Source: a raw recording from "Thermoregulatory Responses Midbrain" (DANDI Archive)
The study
The authors warm larval zebrafish, presumably head-fixed, with a laser whose power follows a random wave, while two-photon microscopy records neuronal calcium one plane at a time and the tail is tracked. It concerns thermoregulatory responses in the midbrain.

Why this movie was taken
It is one of many planes and fish collected to survey activity during fluctuating temperature; it was not chosen for what it shows and may be uneventful. The larva is 5 days old, mitfa-/-, with nuclear GCaMP6s in neurons (elavl3:H2B); each dot is a nucleus, brighter when calcium rises. The vglut2a-mCherry channel is not shown. The field is labelled dorsal midbrain and can include adjoining cerebellum and hindbrain. Left: fluorescence. Right: smoothed rise above each pixel's 30th percentile, scaled by photon noise; speckle, movement or focus drift can also show, and the first seconds may reflect scan onset. It runs 0-490.3 s in 168 frames, about 2.9 s apart (7 raw frames averaged), drift-corrected, 1.04 µm per pixel; orientation may be rotated or mirrored. Stimulus: 22.5 °C at 0 s, 28.9 near 135-140 s, 25.3 at 230 s, 29.9 at 330 s, 25.9 at 460 s, 27.7 at 490 s.

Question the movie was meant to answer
Does neuronal calcium in this plane vary with temperature or tail movement, and if so where and when?

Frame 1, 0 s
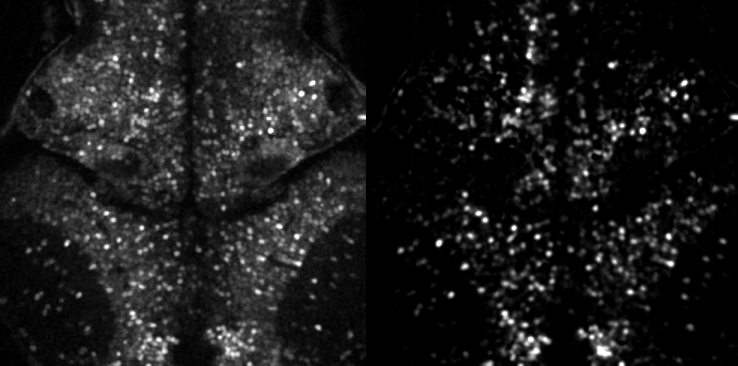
This is the brain of a 5-day-old larva, seen from above. I read the nucleus-rich wedges flanking the midline, wrapped around dim regions with scattered nuclei, as optic tectum: periventricular neurons around a neuropil of dendrites and axons that a nuclear reporter leaves dark. The oblique cleft would then separate tectum from cerebellum and hindbrain, putting the front of the fish at the bottom. The paired dense clusters at the front edge are probably habenula or neighbouring pretectum. These identities rest on shape alone.

In earlier zebrafish work, heat-sensitive trigeminal neurons feed hindbrain circuits, where cells encode warming, cooling or temperature level and help select swims. The fluctuating warmth tests whether neurons here carry such signals or follow movement instead. Because nuclear GCaMP6s rises and decays over seconds, it reports sustained or repeated firing rather than single spikes.

At 22.5 °C, near the coolest point given, many neurons already show raised calcium: scattered cells in both tecta, the paired front clusters, and patches beside the midline in the putative cerebellum and hindbrain. This could be spontaneous activity, but a shared rise this early could also be a response to scan onset, so it cannot yet be assigned to temperature.

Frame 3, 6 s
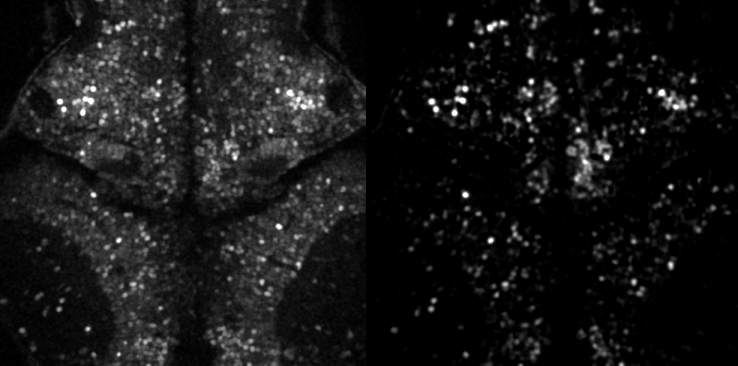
The early, brain-wide calcium rise is subsiding while a few hindbrain groups become more active. The paired front clusters fade over both steps and many tectal neurons dim, as expected if a brief burst of firing had ended and nuclear GCaMP6s were decaying over seconds. This favours a shared response around scan onset, perhaps visual, over a temperature signal: another larva of this dataset, whose water stayed near 22 °C over its first 10 s, shows the same early rise and decline. Spontaneous activity remains possible.

By 3 s, and still at 6 s, a compact cluster near each lateral edge of the putative hindbrain brightens. Such matched recruitment suggests a shared bilateral input or motor command. Just behind the cleft, a patch beside the midline strengthens on one side while its mirror partner fades. This could be granule cells in the cerebellum or a lateralised swim circuit; in other larvae, anterior hindbrain groups bias left and right turns (PMC4841782). The water has already warmed by almost 2 °C and the tail moves for 8% of the first 10 s, so heat, movement and scan onset overlap here and none can be assigned for these hindbrain groups.

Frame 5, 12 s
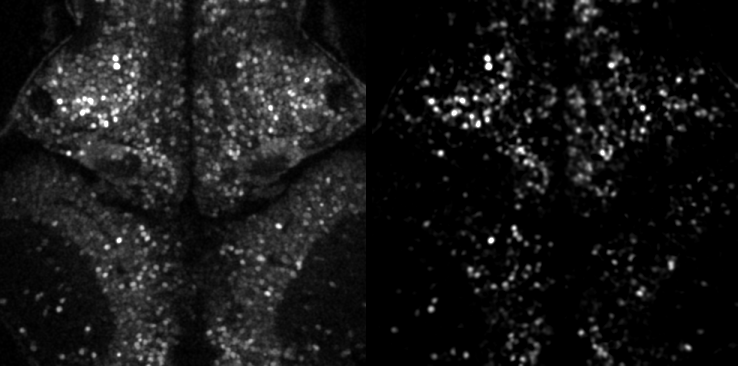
The putative hindbrain moves from a paired pattern to broad activity that is stronger on one side. The matched lateral clusters persist at 9 s. By 12 s about 30 nuclei are bright on each side, but the brightest cells of one lateral cluster have dimmed, while its partner is joined by many strongly active neighbours, including a very bright pair nearer the tail. On that same side, an arc of cells beside the midline, just behind the cleft, strengthens as the opposite, formerly dominant patch dims. On the weaker side, paramedian groups become active, including a ring of small nuclei beside the midline. Tectal neurons change little.

In other larvae, anterior hindbrain populations alternate between sides over seconds to tens of seconds and bias turn direction (PMC4841782, PMC10171858), so this could be one such swing, or activity around a swim. The image smears at 9 s and the tail moves for 8% of the first 10 s, so the larva probably moved just before the new pattern. A small focus shift could exaggerate the loss of some cells. Because the water also warms by 2.5 °C within these 10 s, its steepest rise, this one change cannot be assigned to heat or movement.

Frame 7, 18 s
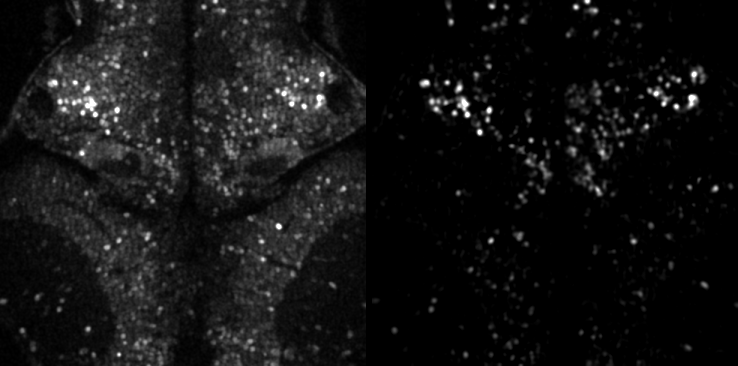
The putative hindbrain returns from a broad, uneven pattern to its paired lateral clusters. The cluster whose brightest cells had dimmed by 12 s is recruited again, a few cells at 15 s and a tight bright group by 18 s, while its partner stays active throughout. Both sides firing together argues against my suggestion of a left-right switch. A shared drive to both sides, perhaps sensory or motor, fits better. The tail moves only 2% of the time from 10 to 20 s, so sustained swimming is not needed.

Elsewhere calcium falls stepwise: the bright pair nearer the tail is fading at 15 s and nearly gone at 18 s, and many tectal cells and the front groups dim. That pace fits nuclear GCaMP6s decaying after a brief burst, plausibly the suspected movement at 9 s. Medial cells across the midline from that pair, including the ring of small nuclei, outlast their mirror partners, and patches just behind the cleft persist weakly on both sides, so some firing probably continues there. A lasting focus change could contribute to the losses, and one recurrence cannot link the lateral clusters to warming.

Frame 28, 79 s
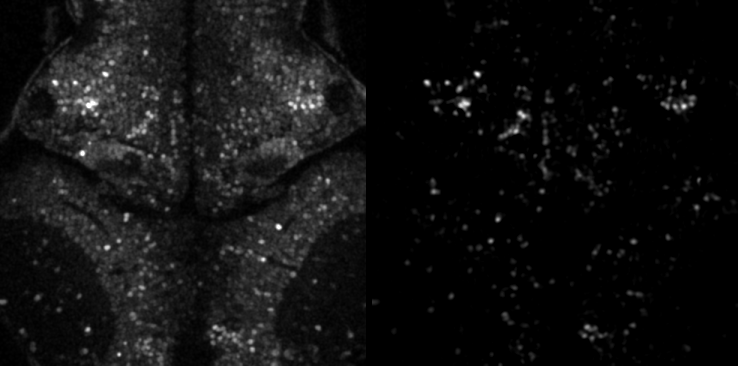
The paired lateral clusters of the putative hindbrain behave as a repeatedly recruited population rather than a steadily active one. After 20 s both are mostly quiet until about 47 s, apart from one-sided activity at 35 s. At 53 s neurons on both sides surge together, one cluster then outlasts the other to 62 s, and both are bright again at 79 s. The water only creeps from about 25 to 27 °C, so this waxing and waning does not simply follow temperature level. The tail is almost still: its only movement after 20 s, 1% of the time, falls in the 50-60 s window of the joint surge. A twitch may belong to that surge, but the 62 and 79 s episodes occur with no recorded movement, so spontaneous firing fits them better than swim-related drive.

The posterior-lateral tectum of one side fires a compact burst at 73 s that is largely gone by 79 s, with nothing comparable opposite; tectal activity is otherwise sparse. Beside the midline, the ring of small nuclei seen at 12-18 s brightens again at 53-56 s and fades over about 10 s while its neighbours stay in place, so this is probably real firing. A column across the midline is active at 29-47 and 79 s, which could be circuit alternation. At 79 s a compact group between one lateral cluster and the midline becomes active without a comparable mirror group.

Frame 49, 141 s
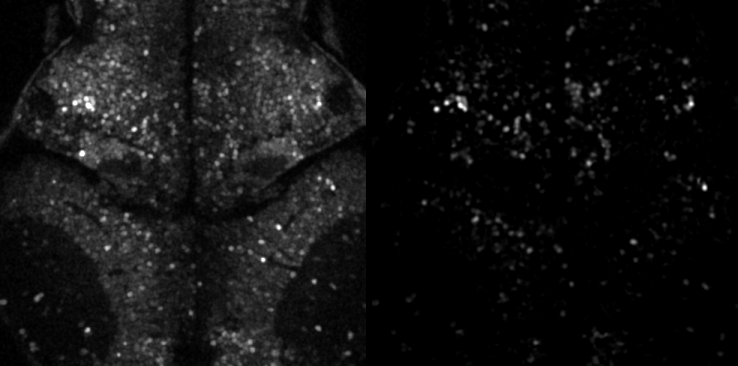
Warming to its peak does not raise calcium uniformly across this plane; hindbrain populations keep changing membership. The lateral clusters are strongest together at 85 s and joint again at 112 s, but at 100 s only one is active. At 120 s the other is dominated by a few very bright cells nearer the midline, and by 141 s it clearly outweighs its partner. They probably receive shared drive plus side-specific input, and neither tracks temperature level. The 85 s episode falls in a window with slight tail movement (1%), but the 112 s one comes with the tail still. Tail movement becomes regular only after about 120 s, at 5-10% of the time, without a matching rise in the lateral clusters.

The column beside the midline behaves differently: it remains active at every sampled time from 79 to 120 s, weakens by 129 s and is largely lost by 141 s, just after peak warmth. Sensitivity to warming rate could explain this, but its activity at 29-47 s shows it is not specific to this rise, and a depth change near 125 s may hasten its loss. Mirror cells join it at 88-120 s, weakening my earlier reciprocal-alternation idea. The ring of small nuclei across the midline flares at 106 s and again at 141 s. Many of the nuclei match those at 56 s, so this is a recurring cell group rather than tissue shifting into view.

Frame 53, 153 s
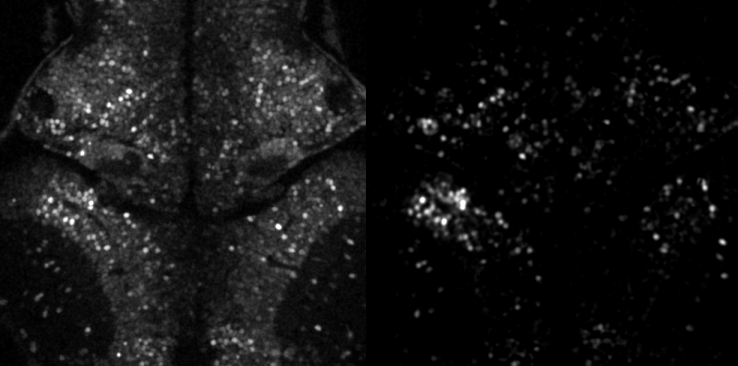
The tectum now produces its strongest local event so far. Between 150 and 153 s, dozens of neurons in the posterior-lateral periventricular layer on one side, just in front of the cleft, raise calcium together, with weaker recruitment along the layer toward the midline. Neighbouring tissue looks much the same in both frames, so a focus jump is unlikely to explain it. The opposite tectum shows only scattered, weaker cells, some already active at 147 s.

In other larvae, compact tectal assemblies fire together spontaneously or when a patch of visual field is stimulated, and mutual excitation between neighbours probably helps recruit them. This falls just after peak warmth, but such one-sided activity argues against a simple response to whole-animal cooling.

In the putative hindbrain, the lateral clusters fade by 147 s and the returned medial patch weakens by 153 s. A different group, a ring of cells near the lateral edge, strengthens over 147-153 s, before the tectal burst, though slow focus drift may contribute there.

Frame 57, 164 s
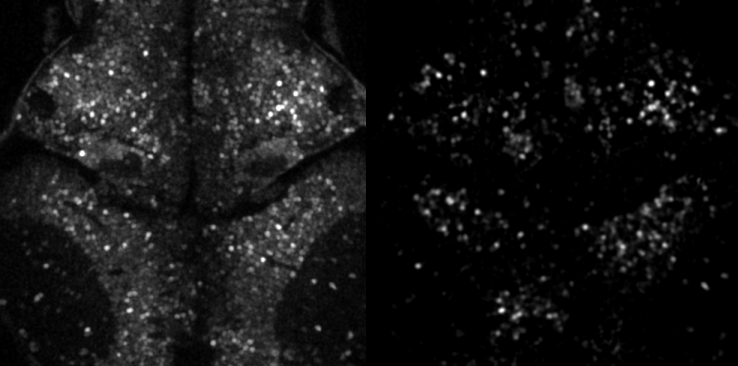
The tectum now recruits its other half, several seconds after the first. The original posterior-lateral assembly is strongest at about 156 s, then fades through 164 s, the gradual loss expected as nuclear GCaMP6s decays after a burst. At 159 s a broader, weaker population switches on across the opposite periventricular layer; by 161 s activity extends further laterally along the cleft and persists. The two assemblies are not mirror images, and the delay is far longer than direct synaptic transmission, so separate spontaneous or visual assemblies, or a slow change in arousal, fit better than simple relay across the midline.

In the putative hindbrain, the lateral cluster on this newly active side starts with one very bright cell at 159 s, adds a few at 161 s and becomes a bright group at 164 s, as one front cluster also strengthens. The ring of small nuclei beside the midline returns at 164 s with nearly the same cells as at 56 s, so it is probably firing even though a small depth change occurs around then. This could be a swim-related state, since the tail moves for 14% of 150-160 s and 7% of the next 10 s. Cooling alone would not explain such staggered recruitment.

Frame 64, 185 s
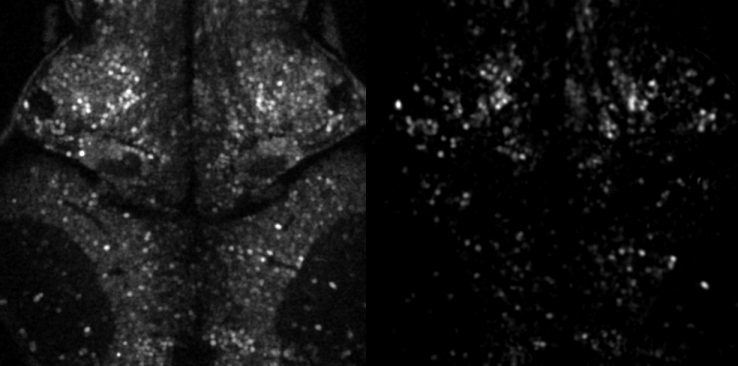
The tectal burst dies away and the putative hindbrain goes quiet with it, before hindbrain signal returns in a different pattern. Both tectal assemblies and the lateral cluster that was bright at 164 s are weak by 170 s, broadly as expected when firing stops and nuclear calcium clears. Part of the later-active tectum briefly re-engages at 176 s and fades again by 182 s, suggesting that its local excitability outlasted the main burst. A narrow chain of hindbrain cells beside the midline, by contrast, stays modestly active from 170 to 182 s.

At 185 s, paired hindbrain groups medial to the lateral clusters brighten in one step while the tectum stays sparse. The tail moves 11-13% of the time from 170 to 190 s and streaked tissue along the midline suggests movement, so a bilateral swim-related drive is plausible, though the movement may also have changed depth. The medial ring of nuclei starts to brighten again at 185 s; because the same cells have recurred since 56 s, it more likely marks firing than tissue moving into the plane. The water is not cooling steadily here: it hovers near 27.7 °C and then warms to 28.3 °C by 185 s, so the step comes during mild rewarming.

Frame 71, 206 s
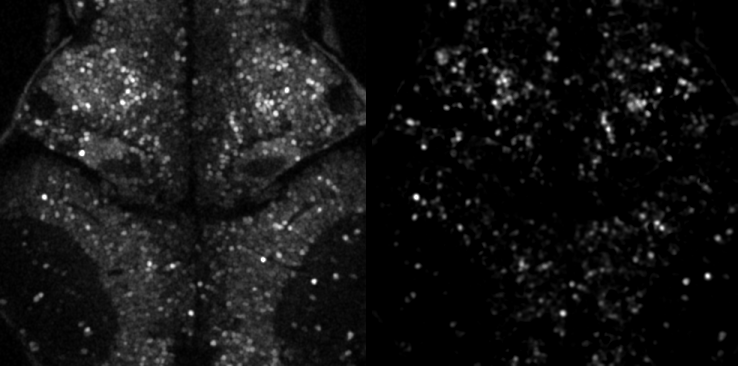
One side of the brain briefly becomes more active, then the putative hindbrain returns to smaller, separate groups. At 188 s, lateral hindbrain neurons and a compact tectal patch beside the neuropil brighten together on the same side. The tectal patch is well in front of the cleft and is mostly dim by 191-194 s, which fits a short burst followed by nuclear calcium clearance. The tail now moves more than at any earlier time, 13% of 180-190 s and 20% of the next 10 s, so shared arousal or a swim-related state could link the two regions, but their coincidence does not show a connection.

The medial ring of nuclei peaks at 185-188 s and fades by 194 s, the same brief rise and decay as in its earlier episodes, so it is probably a short burst, although the midline streaks clear over the same time. Paired paramedian hindbrain cells outlast it and are still bright at 200 s. At 203 s a tight group on the opposite side, nearer the tail, brightens sharply and weakens by 206 s.

The widespread weak signal at 206 s comes with altered texture and outlined tissue edges, so movement or a depth change probably contributes. These brief, side-specific events do not track the overall cooling from 28.3 to 27.0 °C.

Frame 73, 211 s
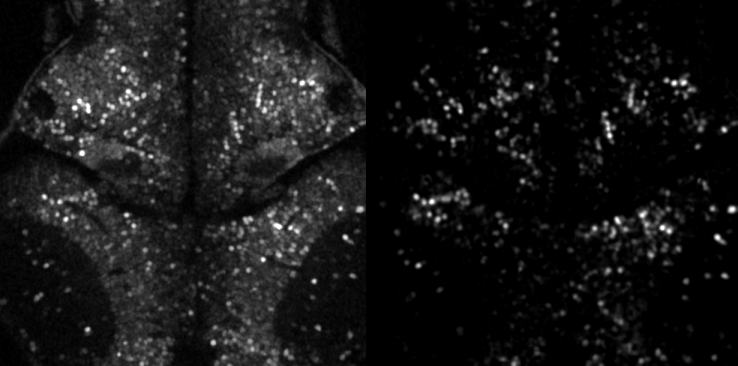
The tectum enters a second large burst, again staggered between sides, but with a gap of only about 3 s. At 208 s, neurons along the posterior periventricular layer on one side, just in front of the cleft, begin to raise calcium, and by 211 s they form a dense active band. The opposite tectum, nearly silent at 208 s, switches on a smaller, more lateral strip by 211 s. The unequal shapes and staggered onset resemble the 153-161 s episode, and such assemblies probably receive shared arousal or visual drive. The water stands at about 26.4 °C here and was near 28 °C in the first burst, so temperature level is a poor explanation, but both begin while it is falling, here by about 1.5 °C since 190 s. Sensitivity to cooling is therefore a candidate. Frequent tail movement, 13-16% of the time, is another possible source of drive.

In the putative hindbrain, one paramedian chain stays active throughout, while broader clusters on both sides thin out and new lateral groups and a narrow chain appear at 211 s. This could accompany a swim, but the abrupt swap of visible cells suggests a depth shift contributes, perhaps also to the later tectal strip.

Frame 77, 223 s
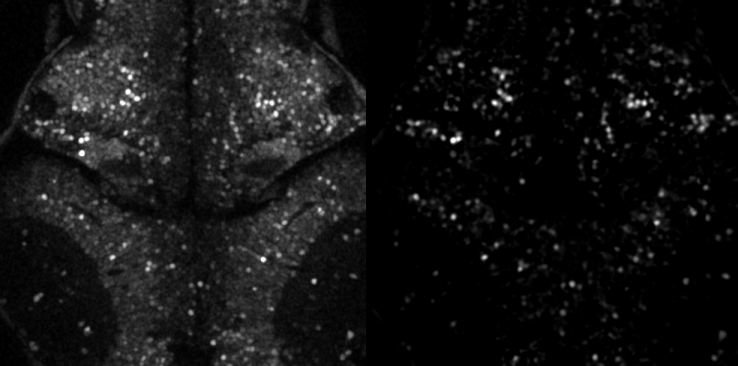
The tectum ends its second burst on both sides together, while small hindbrain groups keep their calcium. Both tectal assemblies peak near 214 s, with the earlier-starting side larger, then fade to a few cells by 223 s. The later-starting side is already weak by 220 s, so unlike the first episode it does not outlast its partner. A change in tissue texture and a newly outlined vessel-like gap at 217 s suggest that a depth shift steepened the first drop. The continuing decline, with little further change in texture, fits firing having stopped and nuclear GCaMP6s decaying.

In the putative hindbrain, the paramedian chain fades over 217-223 s. A tight group beside it appears at 214 s, as the neighbouring narrow chain vanishes, and persists alongside a group across the midline and cells near both lateral edges. Continued firing is likely there, perhaps a motor or arousal state, although the abrupt swap at 214 s could partly reflect depth. With cooling nearly over, these opposite trends argue against one shared temperature response.

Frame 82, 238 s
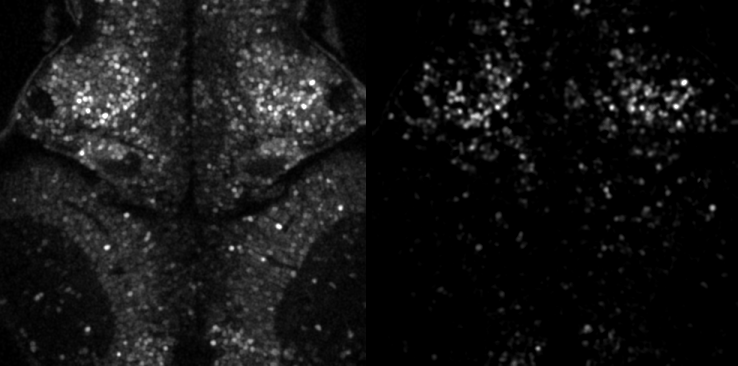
The putative hindbrain recruits dozens of neurons on both sides almost together, its broadest balanced activation in these notes. Small groups left over from the previous episode first fade unevenly, with one tight group gaining a few neighbouring cells at 229 s. Many weakly active cells appear on both sides at 232-235 s, and by 238 s both populations are dense and bright, while cells near the lateral edges mostly dim. The largest depth change so far falls at about 229-235 s, so it probably contributes to the early spread. The medial ring of nuclei fires again at 232-235 s, with the same cells as before, and has begun to fade at 238 s as the larger populations peak, so it may belong to the start of the same event.

This comes just after the coolest point near 230 s, as the water climbs from 25.3 to about 26.3 °C, so early rewarming could be driving it. The tail moves for 9% of 230-240 s, so a swim or arousal is equally plausible, and one turnaround proves nothing.

The tectum does not share the surge: one side's posterior layer brightens weakly at 232 s, before the hindbrain peak, and is largely quiet by 238 s.

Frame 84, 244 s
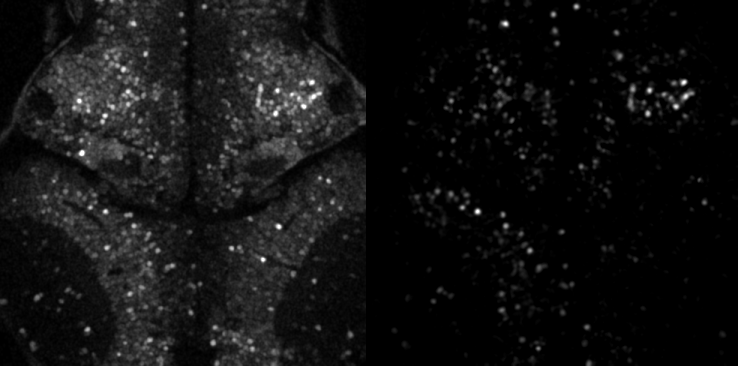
The putative hindbrain's bilateral surge collapses within about 6 s, leaving one lateral cluster firing on its own. Most recruited cells on both sides lose calcium by 241 s, while a handful near one lateral edge, already bright at 238 s, become the strongest signal in the plane and stay bright at 244 s. Its mirror region keeps only weak, scattered cells. A brief common drive followed by persistent, side-specific firing would explain this, perhaps around a swim. The surge's quick end argues against a sustained response to rewarming, though a rapidly adapting one remains possible.

As the surge fades, the tectum opposite the surviving cluster begins to respond: its posterior layer is faint at 241 s and forms a modest band by 244 s, with a few brighter cells and weaker activity toward the midline. The other tectum stays sparse. Weak columns beside the hindbrain midline also appear at 244 s, but altered texture there suggests a depth shift contributes, and it may have sharpened the losses too.

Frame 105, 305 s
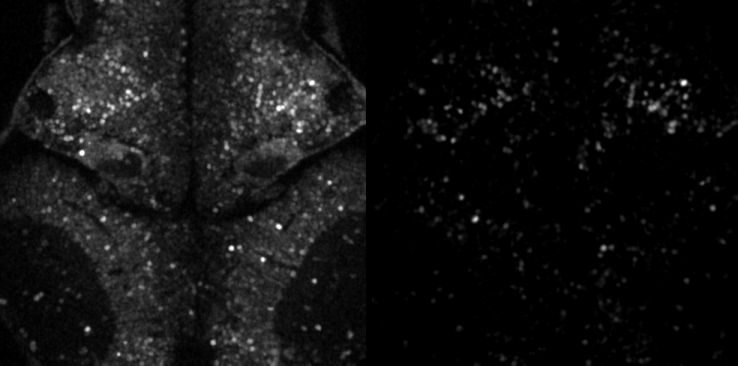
As the water warms to about 27.8 °C at 270 s and then slips back to 26.5 °C at 300 s, the putative hindbrain's activity shifts between sides rather than building steadily. The lateral cluster left after the surge is bright again at 252-256 s, alongside a weaker chain of cells on the other side. By 264 s the cluster has faded and the chain, running from the lateral edge toward the midline, dominates. It stays strong through 271-285 s and dims by 294 s; the first cluster regains calcium at 299-302 s and is already declining by 305 s. This makes slow, incomplete alternation more plausible than my 18 s note allowed, perhaps through mutual inhibition in a turn-biasing circuit. One cycle without turn directions cannot prove it, and depth shifts suggested by outlined edges at 285-294 s may distort some losses.

The tectal band seen at 244 s is gone by 252 s. The same side's posterior layer bursts at about 276 s, fades by 285 s and responds again more weakly at 299-302 s, with no comparable response opposite. Both pulses come as the water cools or has just cooled, like the larger bursts at 153-161 and 208-214 s, so cooling could make such bursts more likely.

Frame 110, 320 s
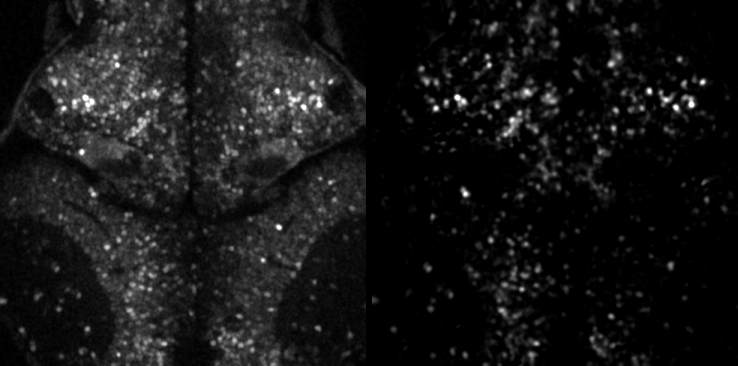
The putative hindbrain swings back to joint firing on both sides. Its leftover activity dims by 308 s, then compact groups near both lateral edges regain calcium at 314 s and are very bright by 317 s. One side still holds several active cells at 311 s, so it has a head start. At 320 s both stay strong, with more neighbours recruited around them. This weakens the slow alternation I favoured at 305 s; shared drive with unequal side-specific persistence fits better, probably arousal or a swim-related state.

The pairs build late in warming, near the 330 s peak, so heat may contribute. But they were also bright together at 18 s in much cooler water, so they are not specific to high temperature.

An oblique medial patch and branching signal just behind the cleft appear abruptly at 311 s with altered texture, suggesting a lasting depth shift. The hazy spread at 320 s, including one medial tectum, may partly share that cause; neither tectum shows a compact burst.

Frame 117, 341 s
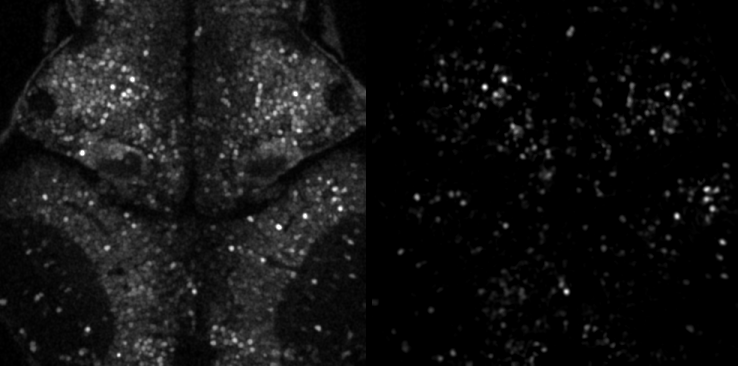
The putative hindbrain's joint activity winds down as the water reaches its warmest point near 330 s, rather than being sustained by it. Both lateral clusters are still strong at 323 s. One loses many of its brightest cells by 326 s, while the other side stays broad, then thins through 329-335 s. This staggered loss suggests unequal persistence after a shared drive. A smaller, more medial group outlasts the broader side and shrinks to a few bright cells by 341 s. Temperature level alone is therefore a poor explanation. Sensitivity to warming rate deserves more weight, since the clearest joint episodes in these notes mostly fall in warming phases, though arousal or swimming could do the same.

In the tectum, only a handful of posterior-lateral cells on one side become bright at 326 s, much less than the earlier bursts. They fade by 338 s, before a somewhat larger group engages on that side at 341 s, as the water begins to cool. The opposite layer shows only weak cells from 329 s. Streaks near the midline at 335-338 s suggest a depth shift, which may steepen some hindbrain losses.

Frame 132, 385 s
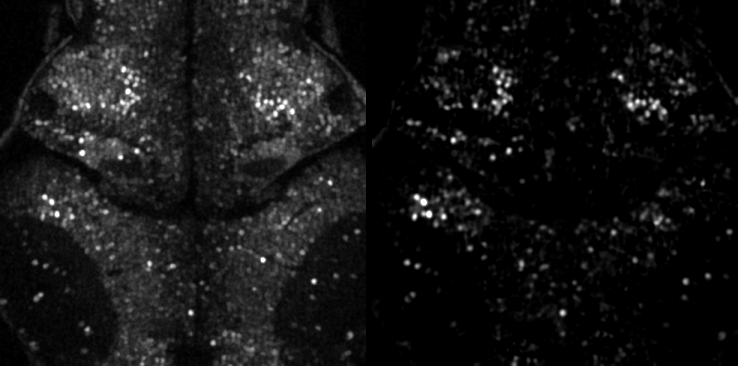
The tectum fires twice as the water cools, while the putative hindbrain stays active and shifts its weight between sides. At 349 s, during the steepest cooling so far (29.2 to 27.4 °C in 10 s), the posterior-lateral layer of one side bursts alone. By 355 s the other tectum answers with a broader population, about 6 s later, the same staggered order as at 153-161 s. Both are largely silent by 370-376 s, while the water rewarms to 28.4 °C. The first side then fires strongly again at 382-385 s, as cooling resumes, with weaker activity opposite. Several bright nuclei there match those of 355 s, so a preferred assembly is probably re-engaged, as mutual excitation would allow, although similar imaging depth at the two times could add to the resemblance. This timing strengthens the link between tectal bursts and cooling.

In the hindbrain, one population builds by 346 s and dominates through 355 s. At 364 s and again at 376 s, a few lateral cells opposite become brightest, and by 385 s both sides are strong. Because this joint activity falls in cooling, it weakens the preference for warming-rate sensitivity I gave hindbrain episodes at 341 s. A new row of cells just behind the cleft at 385 s comes with altered texture, so depth shift may contribute there.

